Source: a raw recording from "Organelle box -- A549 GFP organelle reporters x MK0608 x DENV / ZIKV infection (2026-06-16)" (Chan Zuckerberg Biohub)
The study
Live A549 human lung adenocarcinoma cells, each well carrying one GFP organelle marker and one mCherry virus reporter, are filmed with or without dengue or Zika virus, and with the replication inhibitor MK-0608 or its solvent DMSO.

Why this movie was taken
It is one of 16 fields of the Zika virus plus DMSO (vehicle) well with this marker, collected for comparison with uninfected and MK-0608-treated wells; it was not chosen for what it shows. Top left: GFP-TOMM20 (mitochondrial outer membrane), maximum projection that may not span the whole cell depth. Top right: label-free phase, one plane. Bottom left: mCherry pAL17, a ZIKV translocation sensor; from general knowledge, not the record, such sensors are anchored in the endoplasmic reticulum and move to the nucleus when cut by the viral protease. Bottom right: merge, GFP green, mCherry magenta. Spinning-disk confocal, 0.353 µm per pixel. Four frames, at 0, 6, 12 and 18 h after the first; filming began a few hours after virus was added (exact delay and dose not given). Cells can move, divide or detach unseen between frames. Gamma 0.7, fixed contrast; brightest parts can saturate. No bleaching, drift or focus correction.

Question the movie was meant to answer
Do the sensor's distribution, the mitochondria and the cells change over 18 h in this well, and if so when and in which cells?

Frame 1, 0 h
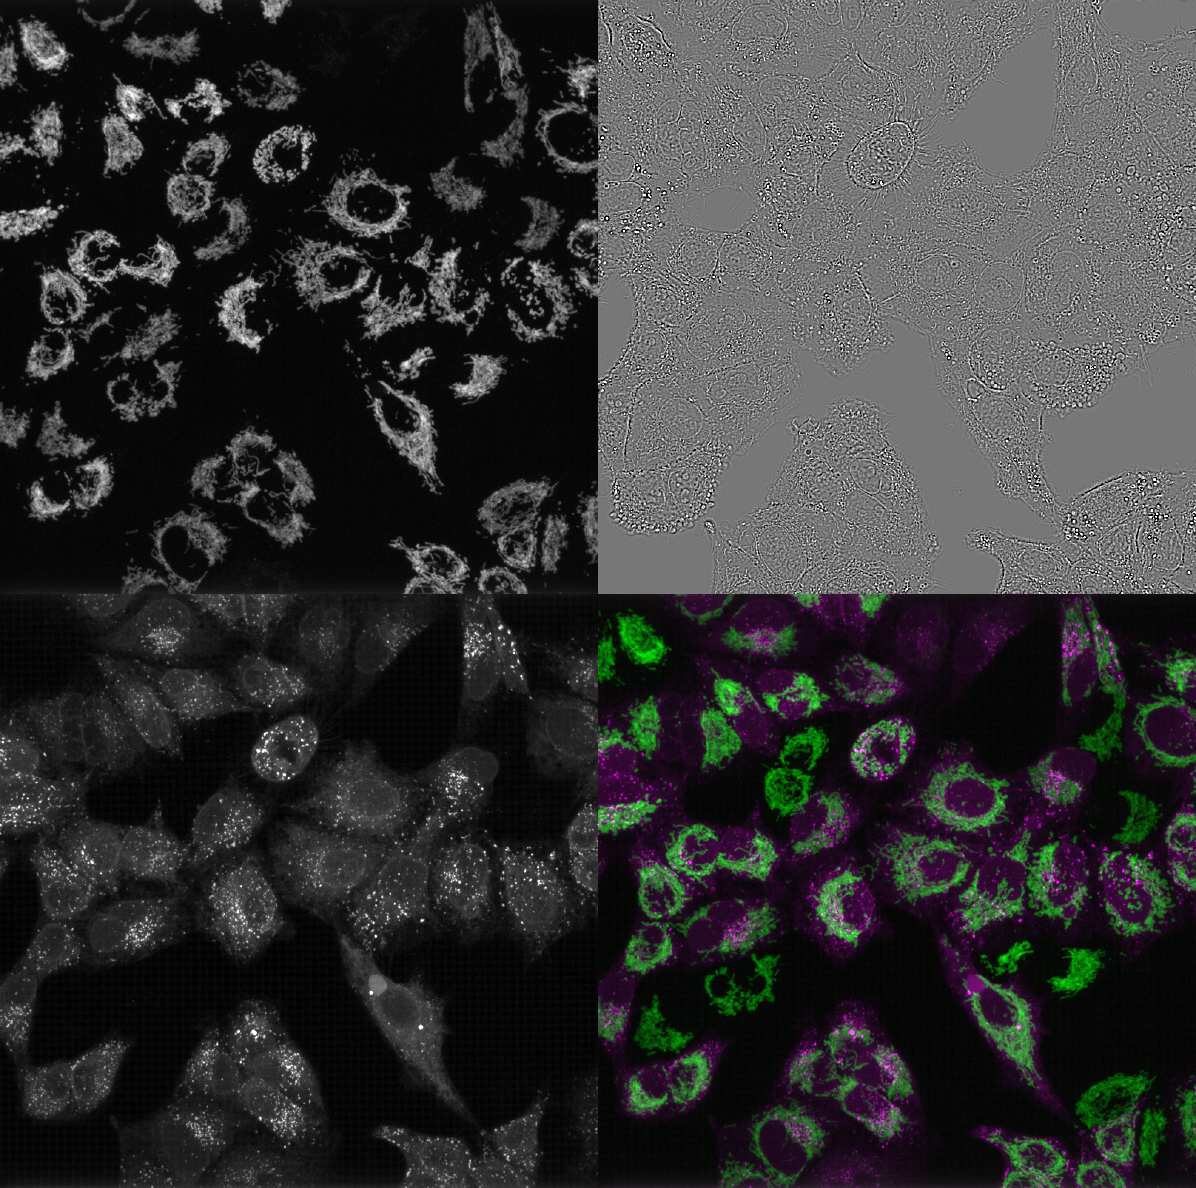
These A549 lung epithelial cells carry GFP-TOMM20 on the mitochondrial outer membrane and, in many but not all cells, the pAL17 sensor. Such sensors are generally tethered to the ER; when Zika's NS2B-NS3 protease is made from viral RNA and cuts the tether, the mCherry part can enter the nucleus. The well therefore asks whether, and in which cells, protease activity appears, and whether mitochondria change with it. DMSO should leave replication unblocked.

At this first time point most cells are spread and attached in islands, and their mitochondria form tubular networks around or to one side of the nucleus. In sensor-positive cells a fine cytoplasmic signal runs into thin rims around many nuclei, as expected of a sensor on the ER and the nuclear envelope continuous with it, so much of it still looks tethered. The many puncta, often clustered beside the nucleus, are probably lysosomes, where red fluorescent proteins cut from their partners can accumulate (PMC10085801, in worms), though nothing here marks them. Many nuclei also contain smooth, moderate signal, but none stands far above its cytoplasm; leak or early cleavage could give this, so it is only a baseline. A few nuclei are already folded or notched. Several GFP-positive cells lack detectable sensor and cannot report infection.

One cell has rounded up on radial retraction fibres, with short mitochondria and an irregular central mass that excludes sensor, perhaps condensed chromosomes. It is probably in mitosis, though stress could look similar; infection cannot be inferred.

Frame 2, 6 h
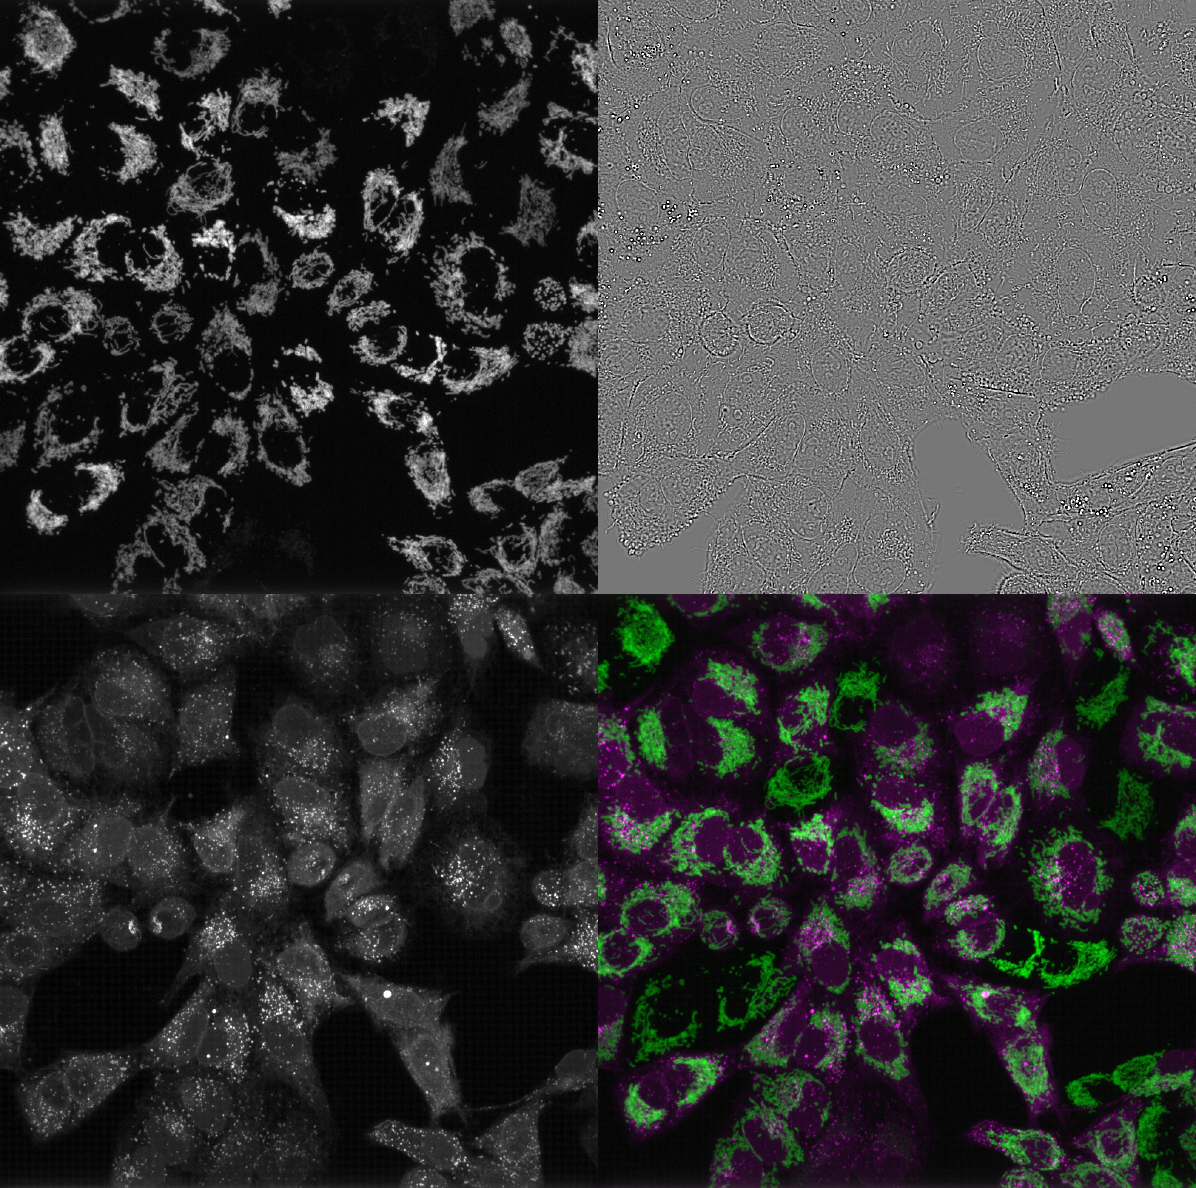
The epithelial cells are still proliferating and closing the monolayer, with no strong protease response yet. Spreading and added cells have cut the open space from about 14% to 6% of the field. At least three pairs of small, rounded neighbours look like newly divided daughters. One pair has dot-like mitochondria, as expected soon after mitotic fission. Another has thread-like mitochondria, with sensor puncta clustered on the facing sides, perhaps around centrosomes turned toward the former bridge. Others lie crowded together in the centre, with thin nuclei pressed side by side. The divisions themselves fell between frames, and the rounded cell of 0 h cannot be traced.

The sensor remains mostly cytoplasmic and punctate, and many nuclei keep a thin sensor rim. The first hint of redistribution is in single cells: one, recognisable since 0 h by its cap of puncta beside the nucleus, has roughly doubled its smooth nuclear signal while its cytoplasm has hardly changed. That fits early cleavage, but the step is small enough for leak or a change of focus to contribute. In most cells viral protease may still be scarce, or these cells may be uninfected. Most spread cells keep tubular mitochondrial networks, often polarised to one side of the nucleus, so no widespread mitochondrial collapse has begun.

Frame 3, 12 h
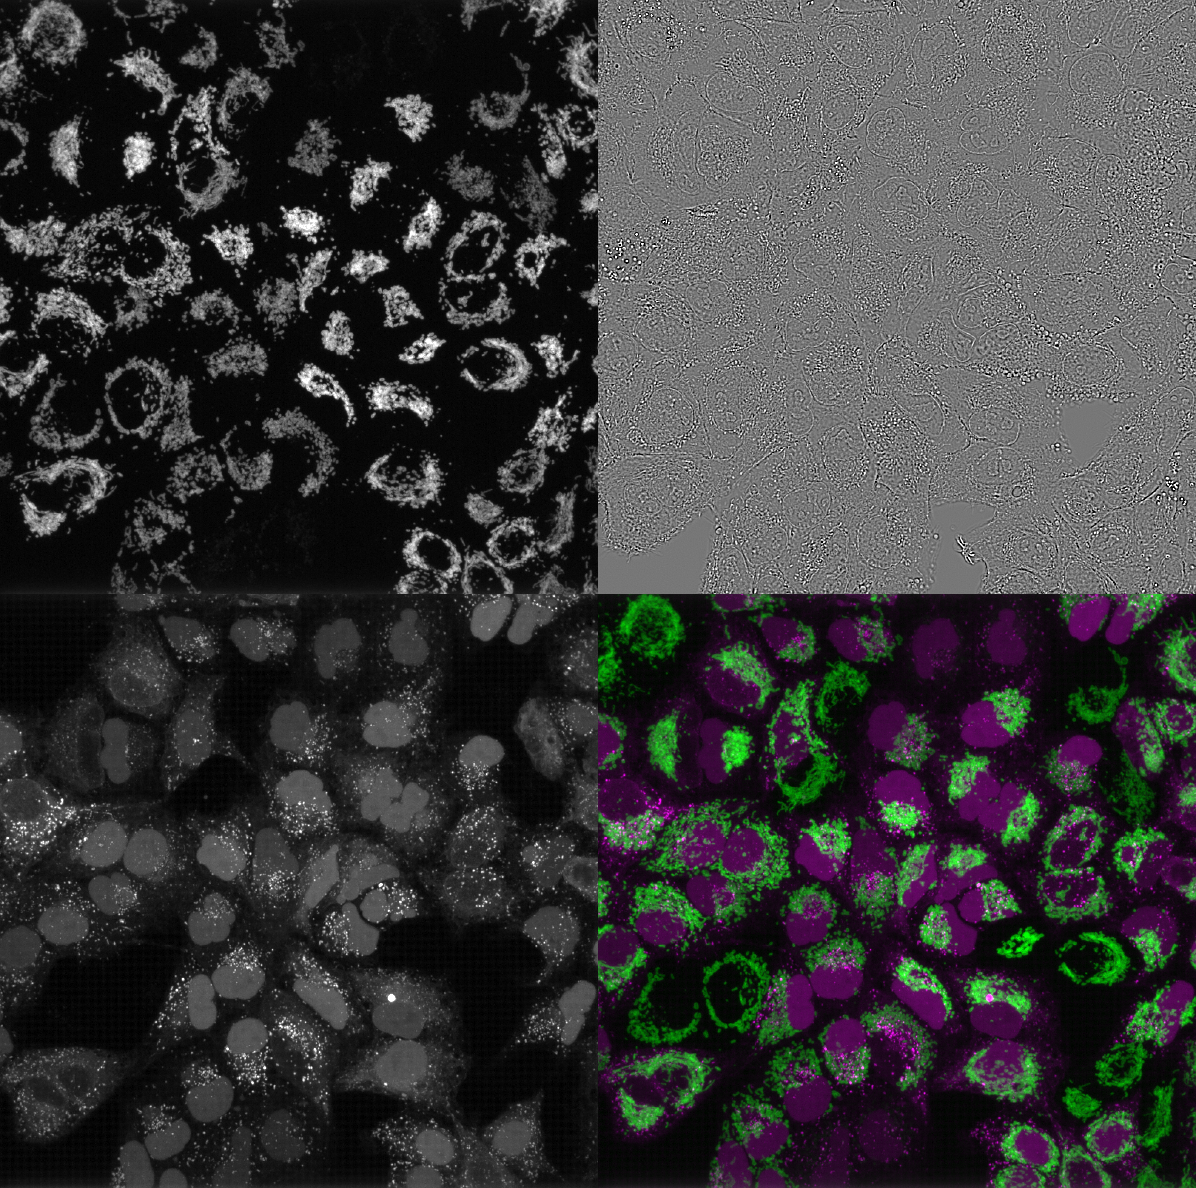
Most sensor-positive cells now show what Zika protease activity predicts. Their nuclei have filled smoothly with pAL17 mCherry, lost their sensor rims and stand well above a dimmed cytoplasm, which argues for redistribution rather than just more expression. In the cell that hinted at it by 6 h, nuclear signal has risen a further two- to threefold. NS2B-NS3 has probably accumulated enough, as viral RNA is translated and copied, to cut much of the ER-tethered pool; a similar ER-anchored reporter began moving about 8 h after dengue infection (PMC9640912). Puncta persist, as expected if they are lysosomal mCherry. The switch is not universal: two adjoining cells at the lower left keep nuclei less than half as bright as their cytoplasm, and several others stay mainly punctate or rimmed. Two unresponsive cells on the right lie where one large cell lay at 6 h, so that cell has probably divided.

Many responders have kidney-shaped or lobed nuclei, with mitochondria in a compact mass at the indentation. Notched nuclei and one-sided mitochondria existed before, so part of this is baseline. In Zika infection, replication compartments gather ER beside the nucleus (PMC10754076), and could deepen dents; here that is a guess. Mitochondria are also shortening: two adjoining responders on the left have changed from threads to short rods and grains. Cells still cover more of the gaps, without widespread loss.

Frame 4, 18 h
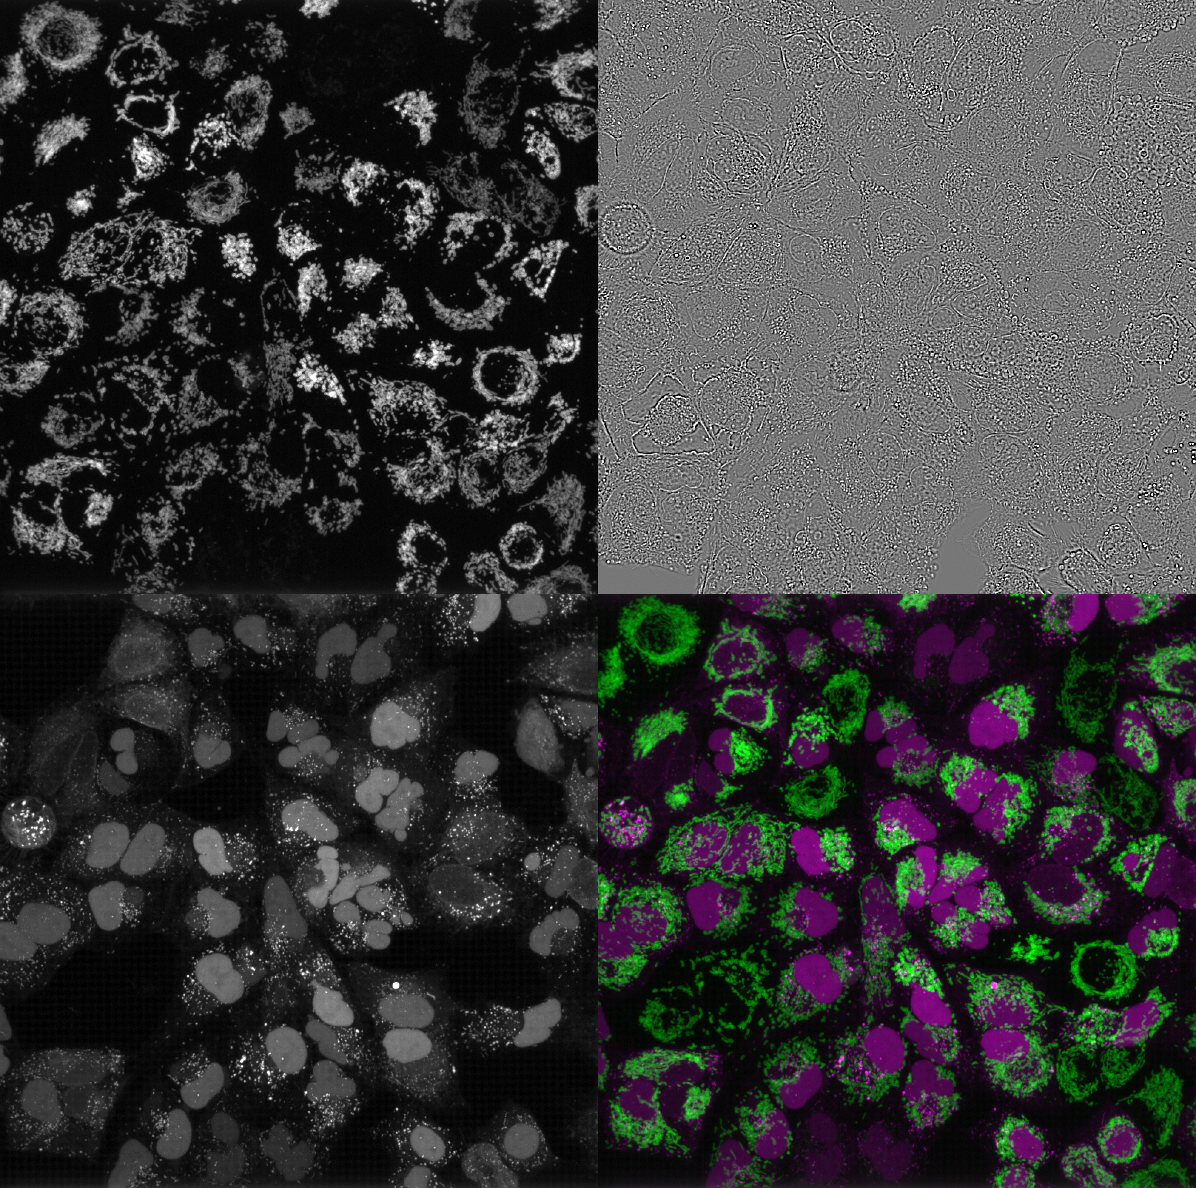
The protease response is being sustained and is reaching late cells: most sensor-positive nuclei stay filled with pAL17 mCherry, many more brightly. In the lower-left group, one nucleus has gone from under half its cytoplasm's brightness to clearly above it, suggesting delayed cleavage, while a neighbouring nucleus stays darker than its cytoplasm. Several other cells, at the upper left and right, keep cytoplasmic sensor and nuclear rims. Two of these sit side by side where one lay at 12 h, so unresponsive cells can probably still divide.

Some nuclei have become more deformed, pinching into several lobes. The central cluster belongs partly to separate neighbours, each with its own mitochondrial mass, where small cells were crowded at 6 h. Perinuclear replication compartments could press on nuclei, but crowding, faulty division or fusion could look similar.

Mitochondria have shortened further across the field, and the compact masses now look grainier, suggesting fission or swelling. The two adjoining left-hand responders differ: grainy at 12 h, their mitochondria now include long threads again, so nuclear sensor does not predict one form. A round cell at the left, on retraction fibres and with scattered mitochondria, lies where a puncta-rich unresponsive cell was and may be mitotic or dying. A sensor-negative cell above the lower-left group has shrunk from its neighbours, opening a small space. Otherwise the layer is nearly closed, without widespread loss.

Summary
These A549 cells carry a sensor expected to stay on the ER until Zika's NS2B-NS3 protease cuts it, freeing mCherry to enter the nucleus. At 0 h the sensor was cytoplasmic and punctate, with thin nuclear rims and modest nuclear signal, and mitochondria were mostly tubular networks. At 6 h pairs of small cells suggested recent divisions, open space had fallen from about 14% to 6%, and only single cells hinted at nuclear entry. By 12 h most sensor-positive nuclei had filled smoothly above a dimmed cytoplasm, as expected once translation and replication of viral RNA have supplied enough protease. Many of these cells had indented nuclei with mitochondria compacted at the dent, and mitochondria had begun to shorten. By 18 h many filled nuclei were brighter, a late cell had responded, several cells still had not, some nuclei were more deeply lobed and mitochondria were grainier. The layer nearly closed, without widespread loss.

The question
Yes for the sensor, partly for the rest. Most sensor-positive cells switch mainly between the 6 and 12 h frames and stay switched; one traceable cell began by 6 h, one lower-left cell lagged to 18 h, and several at the upper left and right never switched. The two uninfected fields compared (DMSO and MK-0608) keep rimmed, unfilled nuclei through 18 h, and infected MK-0608 fields fill later and in fewer cells, so the nuclear filling is best explained by Zika replication rather than drift in culture or imaging. Mitochondria become less thread-like by 12 and 18 h here and in another field of this well, but hardly in the uninfected fields; no single form goes with nuclear sensor. Nuclear dents and one-sided mitochondria also occur before the switch and without virus, so they are less specific. Few fields were compared, six-hour gaps prevent secure tracking, and sensor-negative cells cannot report infection.

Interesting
1. Some sensor-filled nuclei become kidney-shaped, then lobed, with mitochondria in the dents. Replication compartments, or the cytoskeleton that Zika gathers around the nucleus (PMC10766649), may press on them; but notched nuclei exist at 0 h and in uninfected cells, and the central cluster arose among crowded new daughters. Test with ER, dsRNA, lamin and membrane labels, imaged every 10–15 minutes with MK-0608 controls.

2. Two adjoining left-hand responders go from threadlike mitochondria at 0 h to short grains at 12 h, then partly back to long threads at 18 h, while neighbours stay grainy. Zika fragments mitochondria in neural cells (PMC7785723), but recovery, cell cycle or focus could matter here. One pair makes this weak; score mitochondrial length against time since nuclear entry, and test DRP1 or mitofusin loss.

3. Of two cells without detectable sensor just above the lower-left group, one shrinks from its neighbours by 18 h and the other's mitochondrial ring at 12 h becomes scattered and short. They may be infected but unreported, or responding to stress or neighbours' signals. Identity across frames is only probable. Stain for NS3 or envelope protein afterwards, and block interferon signalling.

